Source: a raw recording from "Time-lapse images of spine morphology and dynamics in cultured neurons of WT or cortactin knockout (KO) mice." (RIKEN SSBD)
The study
Cortactin is an F-actin- and Arp2/3-binding protein concentrated in dendritic spines. Two confocal experiments compare wild-type and knockout neurons: one follows spine shape over 80 min, the other follows actin turnover in single spines by photobleaching (FRAP).

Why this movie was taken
It is one knockout recording from the FRAP experiment, collected for comparison with wild type. Three panels show the same 8.2 x 8.2 µm field of a living neuron: left, GFP-actin; middle, a red channel inferred to be a cell fill showing volume (construct not recorded); right, merge, GFP-actin green and red channel magenta. There are 23 frames from 0 to 332 s, about 15 s apart. Frames 1 and 2 (0 and 15 s) precede the bleach, inferred at about 20-21 s; frame 3 (32 s) is the first after it, so the first 11-12 s after bleaching are not seen. The target, inferred from the images, is about 36% from the left and 53% from the top of each panel. The bleach light can also bleach the red label. No drug is recorded. Each frame is a maximum projection of 9 lightly smoothed planes 0.5 µm apart, so depth is lost; contrast is fixed, with no drift or bleaching correction. Culture type and age are not recorded.

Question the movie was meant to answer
How does GFP-actin fluorescence in the targeted spine of a cortactin-knockout neuron change after photobleaching, and over what time, relative to the red channel and neighbouring spines?

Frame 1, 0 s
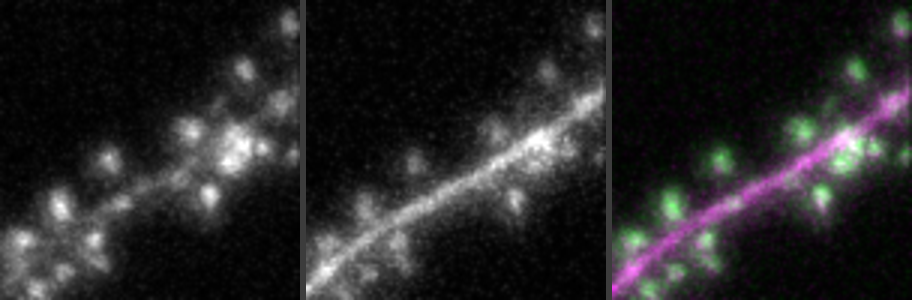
The neuron here is a stretch of dendrite studded with spines, the small protrusions that usually carry the receiving side of excitatory synapses. Actin is concentrated in the spine heads: GFP-actin is bright there and weak along the shaft, while the presumed volume fill is strongest in the shaft and faint in the heads, so the heads hold far more actin than their small volume explains. The knockout spines therefore still accumulate actin without cortactin, though this frame alone cannot say whether they do so as well as wild type.

In spines generally, most filaments turn over within about a minute, adding monomers at one end and losing them at the other, with a smaller stable pool. Cortactin normally binds Arp2/3 and stabilises filament branches, so its loss could alter turnover or the stable fraction.

The bleach will darken GFP-actin in one spine, probably the well-separated head beside the middle of this stretch. Unbound monomers should exchange through the neck within seconds, so slower recovery would mainly report filaments replacing bleached subunits. For now that head is unbleached and actin-rich, like its neighbours, which gives the baseline. Its neck is not resolved, and a single image cannot reveal the turnover.

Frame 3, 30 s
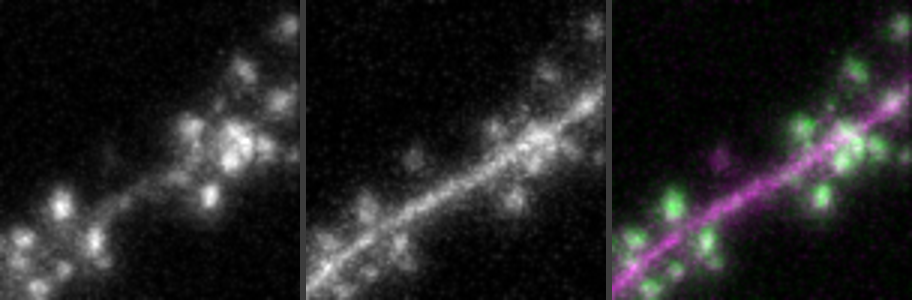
The targeted spine still holds its actin, but the bleach has destroyed the GFP on most of it. The isolated head keeps only about 16% of its earlier GFP-actin signal, while its presumed volume fill persists in the same place, so the spine has neither retracted nor visibly collapsed. The fill is about a quarter dimmer there, against about a tenth across the field, so the bleach light probably took a little of that label too. Neighbouring heads keep their GFP-actin, which rules out a general loss of label.

Some 11-12 s have already passed since the bleach. In other neurons monomers cross the neck in under a second and make up only about 12% of spine actin (PMC4122166), so the faint remnant suggests that most of this knockout spine's actin is held in filaments whose bleached subunits have not yet been replaced. A restrictive neck could also slow refilling.

The shaft beside the target has dimmed too, with a small actin-rich spot there losing nearly half its signal. Bleach light probably reached it, perhaps with bleached monomers leaving the spine, so local supply of fluorescent actin may be slightly reduced. Recovery should be judged against this low starting level.

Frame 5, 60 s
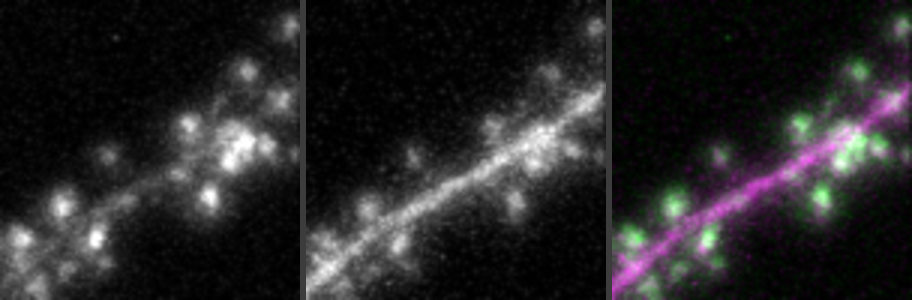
The knockout spine is rebuilding its actin with fresh subunits. GFP-actin in the targeted head was about 16% of its pre-bleach level at 30 s, formed a distinct spot by 45 s at about 42%, and has reached about 55% now, some 40 s after the bleach. The first step is about twice the second. The head was already less bright than its largest neighbours before the bleach, so its own earlier level is the fairer reference.

The returning GFP-actin is concentrated in the head, at least as bright there as in the nearby shaft, although the presumed volume fill is far weaker in the head. Free monomers alone would roughly follow volume, so most of this signal is probably subunits joining filaments while bleached ones leave. Filament turnover therefore continues without cortactin; whether its rate is normal needs the wild-type comparison.

The head's fill, dimmed just after the bleach, is back near its starting level by 45 s and then steady. Part of that dip was shared by the whole field, but its quick return gives no sign of a blocked neck, and swelling does not explain the actin gain. Filaments not yet exchanged, including any stable pool, probably account for much of the remaining deficit.

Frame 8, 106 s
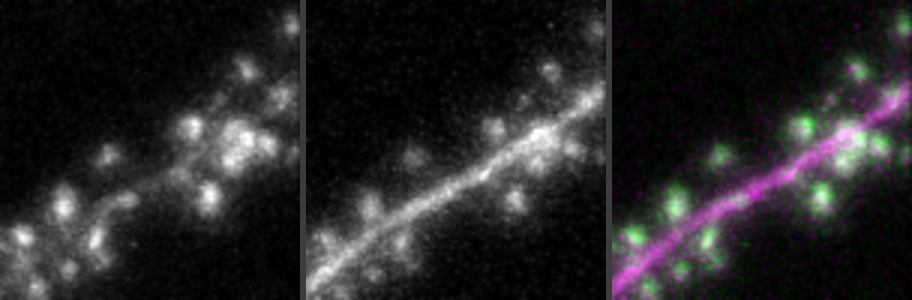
The knockout spine keeps replacing bleached actin, but more slowly. The targeted head's GFP-actin climbs from about 55% of its pre-bleach level at 60 s to about 80% by 106 s, about 85 s after the bleach, a smaller gain per image on average than at first. Its presumed volume fill stays faint and rises far less, by about a tenth, so the increase again points mainly to incorporation into filaments rather than swelling. A fast rise followed by this slower one fits filaments exchanging at different rates, although a narrow neck or a locally depleted supply of fluorescent actin could also slow it.

The small actin-rich spot on the shaft near the target, dimmed by the bleach, has returned almost to its earlier brightness, so actin there is probably exchanging too.

An unbleached spine on the opposite side of the shaft lost some of its peak GFP-actin by 75 s and looks more elongated, probably from rearranging or tilting. Neighbours therefore fluctuate themselves, and no single one is a steady reference.

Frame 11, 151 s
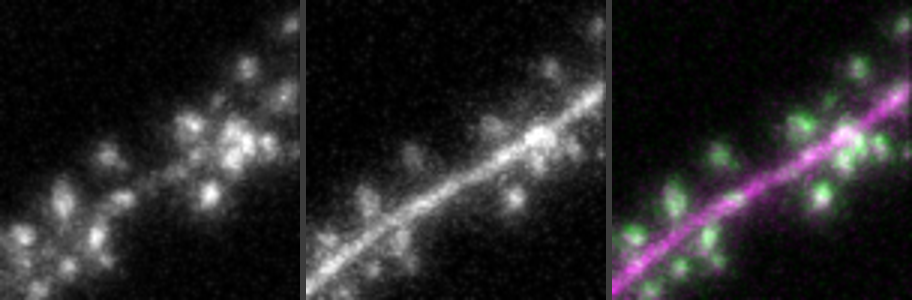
The knockout spine is still exchanging actin, now with a slower and uneven gain. From 106 to 151 s, about 85 to 130 s after the bleach, GFP-actin in the targeted head dips slightly and then climbs, from about 80% to about 90% of its own pre-bleach level. The gain is only a little larger than frame-to-frame variation, so this interval alone does not settle the slope. Its presumed volume fill stays close to its starting level, so neither a swelling nor a shrinking head accounts for much of the change.

A slowing rise is what would be expected once most fast-turning filaments have exchanged and slower ones remain. The deficit left is only about a tenth, so any bleached pool that has not exchanged by now is probably small.

Unbleached neighbours are still remodelling: the head beyond the target toward the large cluster loses its compact peak by 121 s and stays more spread, and the one on the other side is dimmer at its peak and elongated by 151 s. The first keeps its total GFP-actin and the second loses only a few per cent, so the narrowing gap comes mainly from the target's recovery.

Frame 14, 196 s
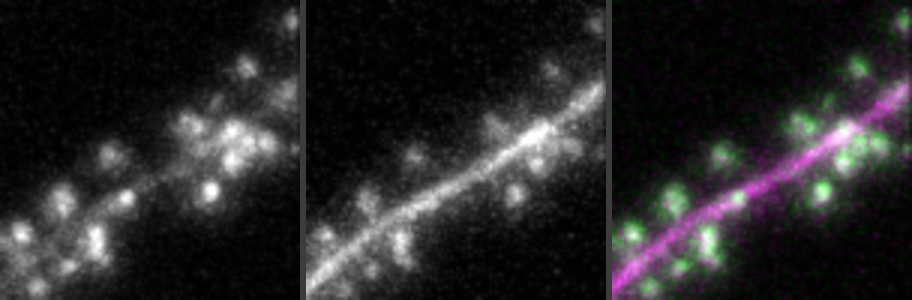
The targeted knockout spine is close to its original GFP-actin content: the head's total goes from about 90% of pre-bleach at 151 s to about 97% at 196 s, about 175 s after the bleach. Its presumed volume fill rises by about an eighth over the same images, so this last step could come from a slightly larger head, or one turned toward the viewer, as easily as from further exchange. Relative to fill, actin holds at about 85% of its earlier level. Either way, little of the spine's actin can still be bleached.

The actin-rich spot on the nearby shaft tightens and brightens by 166 s and stays that way, now outshining the target and about a third above its own pre-bleach level, with hardly any rise in the fill. Actin is probably being concentrated there, either in a shaft patch or in a short spine overlying the shaft, since depth is lost. Fluorescent actin is thus available beside the target.

The unbleached spine across the shaft gains GFP-actin along an elongated profile, and its fill brightens about as much, so it has probably swelled or tilted rather than enriched its actin.

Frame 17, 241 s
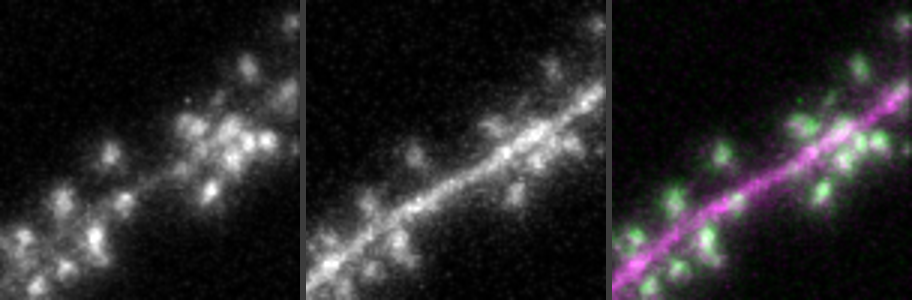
The targeted knockout spine has regained its original GFP-actin signal. By 226 to 241 s, about 205-220 s after the bleach, the head's total is level with its pre-bleach value, and its actin has gathered into a tighter, brighter focus. The presumed volume fill is now about a quarter stronger than before the bleach, so the head has probably enlarged somewhat or turned. Measured against that fill, GFP-actin is still about 15-20% short, so returned signal is not the same as every filament having been replaced.

The head remains less bright at its peak than most large neighbours, as it was before the bleach. The isolated unbleached head across the shaft beside the large cluster loses a little peak GFP-actin from 226 s and narrows into a slanted profile, another sign of continuing remodelling.

The actin-rich spot on the shaft fades from 211 s but still outshines the target and stays above its pre-bleach level. Its strongest concentration was therefore transient, probably a short-lived actin assembly or a small spine shifting over the shaft.

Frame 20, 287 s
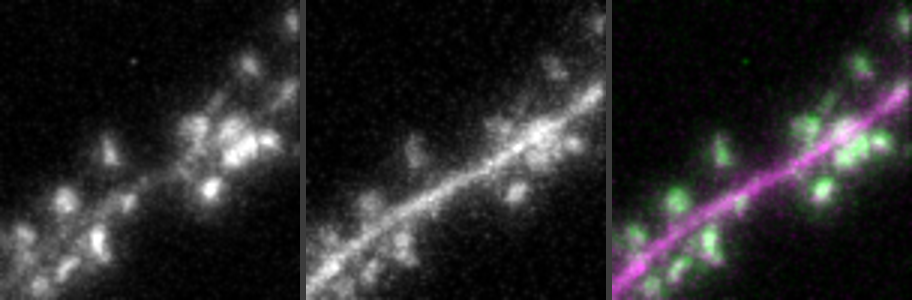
The targeted knockout spine is now changing shape more than it is gaining actin. Its compact actin focus at 241 s becomes wedge-shaped, then stretches into a narrow profile pointing away from the shaft by 272-287 s. Total GFP-actin stays at or slightly above its pre-bleach level, about 265 s after the bleach. The presumed volume fill lengthens too and stays raised, so the head itself has probably elongated or tilted, rather than actin merely shifting inside it. Actin assembly at the tip could drive such remodelling, which would mean that a spine lacking cortactin still has a motile cytoskeleton.

Across the shaft, the isolated unbleached spine beside the large cluster rounds up by 272-287 s. Its GFP-actin rises by nearly a fifth from 241 s while its fill rises by about a tenth, so it has probably grown or turned as well as gathered its actin. The actin-rich spot near the target dims and has edged away from the shaft's axis on the side opposite the target by about 0.1 µm, which slightly favours a short spine over a patch inside the shaft.

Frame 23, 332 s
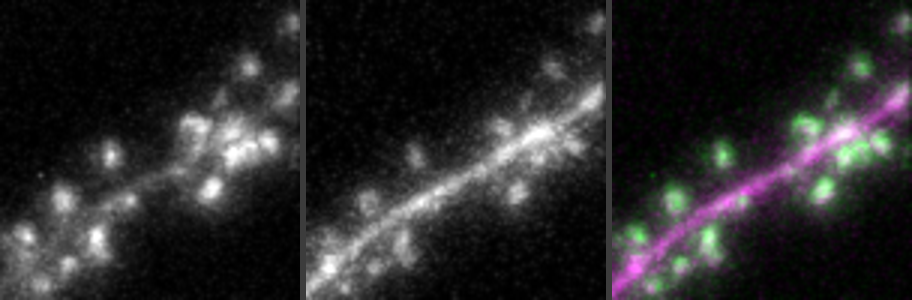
The targeted knockout spine has pulled back into a compact head, so its elongation by 287 s was a reversible change of shape or tilt. GFP-actin shortens and broadens at 302 s and gathers into a small central focus by 332 s that is brighter than before the bleach. Total GFP-actin rises slightly over these images while the presumed volume fill is steady, so packing explains only part of the brighter peak.

The head beyond the target toward the large cluster spreads into a broad arc, while the isolated spine across the shaft stays bright and compact, so neighbours continue to differ in their remodelling.

About 311 s after the bleach, this spine has fully regained its actin signal: total GFP-actin and fill are each about 15% above their pre-bleach levels, against a rise of about 8-9% across the field. About four fifths of the original level was back within 85 s, and the rest returned slowly. Rapid filament exchange persists without cortactin, and no lasting bleached pool is evident here. In another study of cortactin-knockout hippocampal neurons, basal spine actin turnover matched wild type (PMC8303107); judging that here would need many spines.

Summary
This knockout neuron concentrates actin in its spine heads, while the presumed volume fill is strongest in the shaft. In spines generally, filaments continually add fresh monomers and lose old ones, so a bleached head refills with fluorescent actin as its filaments turn over. The targeted head was bright at 0-15 s and fell to about 16% of its GFP-actin at 32 s, while most of its fill remained, so the spine persisted. GFP-actin reached about half its earlier level by 60 s and about 80% by 106 s, then rose more slowly and unevenly to its pre-bleach level by about 196-241 s. The head elongated by 272-287 s and compacted again by 332 s. Its fill also rose modestly, so some of the late gain is probably enlargement or tilt rather than exchange. Unbleached neighbours also shifted, spread and tightened throughout. Without cortactin, this spine therefore still exchanges much of its actin within a minute or two and still remodels.

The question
Largely answered for this spine. GFP-actin in the targeted head fell to about 16% by 32 s, passed half of its pre-bleach level about 35 s after the bleach, reached about 80% by 106 s, about 85 s after it, and was fully back by about 205 s after it, ending about 15% higher. The fill dipped briefly by about a quarter, partly a field-wide dip, and was nearly back by 45 s; later it rose by some 15-30%. Relative to that fill, actin recovered to about 80% by 106 s, stayed mostly at 75-90% until 302 s, and was near 100% at the end. Neighbours kept their GFP-actin when the target darkened, and four of them measured from 121 s showed little or no steady trend, while the target kept rising. No stable bleached pool is evident, though a small one could be hidden by enlargement. The single wild-type recording also passed half by about 60 s and regained its starting level by about 211-226 s, with a larger rise in fill, so these two spines give no sign of a large difference; one spine each cannot show how cortactin loss alters turnover. Elsewhere, basal spine actin dynamics were unchanged in cortactin-knockout neurons (PMC8303107).

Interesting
1. The target's fill rose by roughly 15-30% late in the movie, and its actin and fill stretched away from the shaft by 272-287 s before compacting by 332 s. In another FRAP study most spines had enlarged 315 s after bleaching (PMC4122166), so the bleach itself may promote growth, but tilting or spontaneous remodelling is possible, since one unbleached neighbour also gained fill. Faster 3D imaging with a membrane marker and mock-bleached spines, with and without Arp2/3 or formin inhibition, could separate them.

2. The actin-rich spot on the shaft near the target recovered from the bleach by about 90-106 s, then overshot by about a third at 166-196 s with hardly any further rise in fill, and faded toward its starting peak, lying slightly off the shaft's axis in several images from 257 s. It may be a short spine or a transient actin patch; I slightly favour a spine. Super-resolution 3D imaging with a postsynaptic marker such as PSD-95 would test this.

3. The unbleached head beyond the target, toward the large cluster, changed from compact to broad, two-lobed or arc-shaped actin without losing total GFP-actin. Separate assembly sites within one head are possible, but overlapping spines are too; confidence is low. Higher-resolution 3D imaging with an Arp2/3 marker, in both genotypes, could decide.

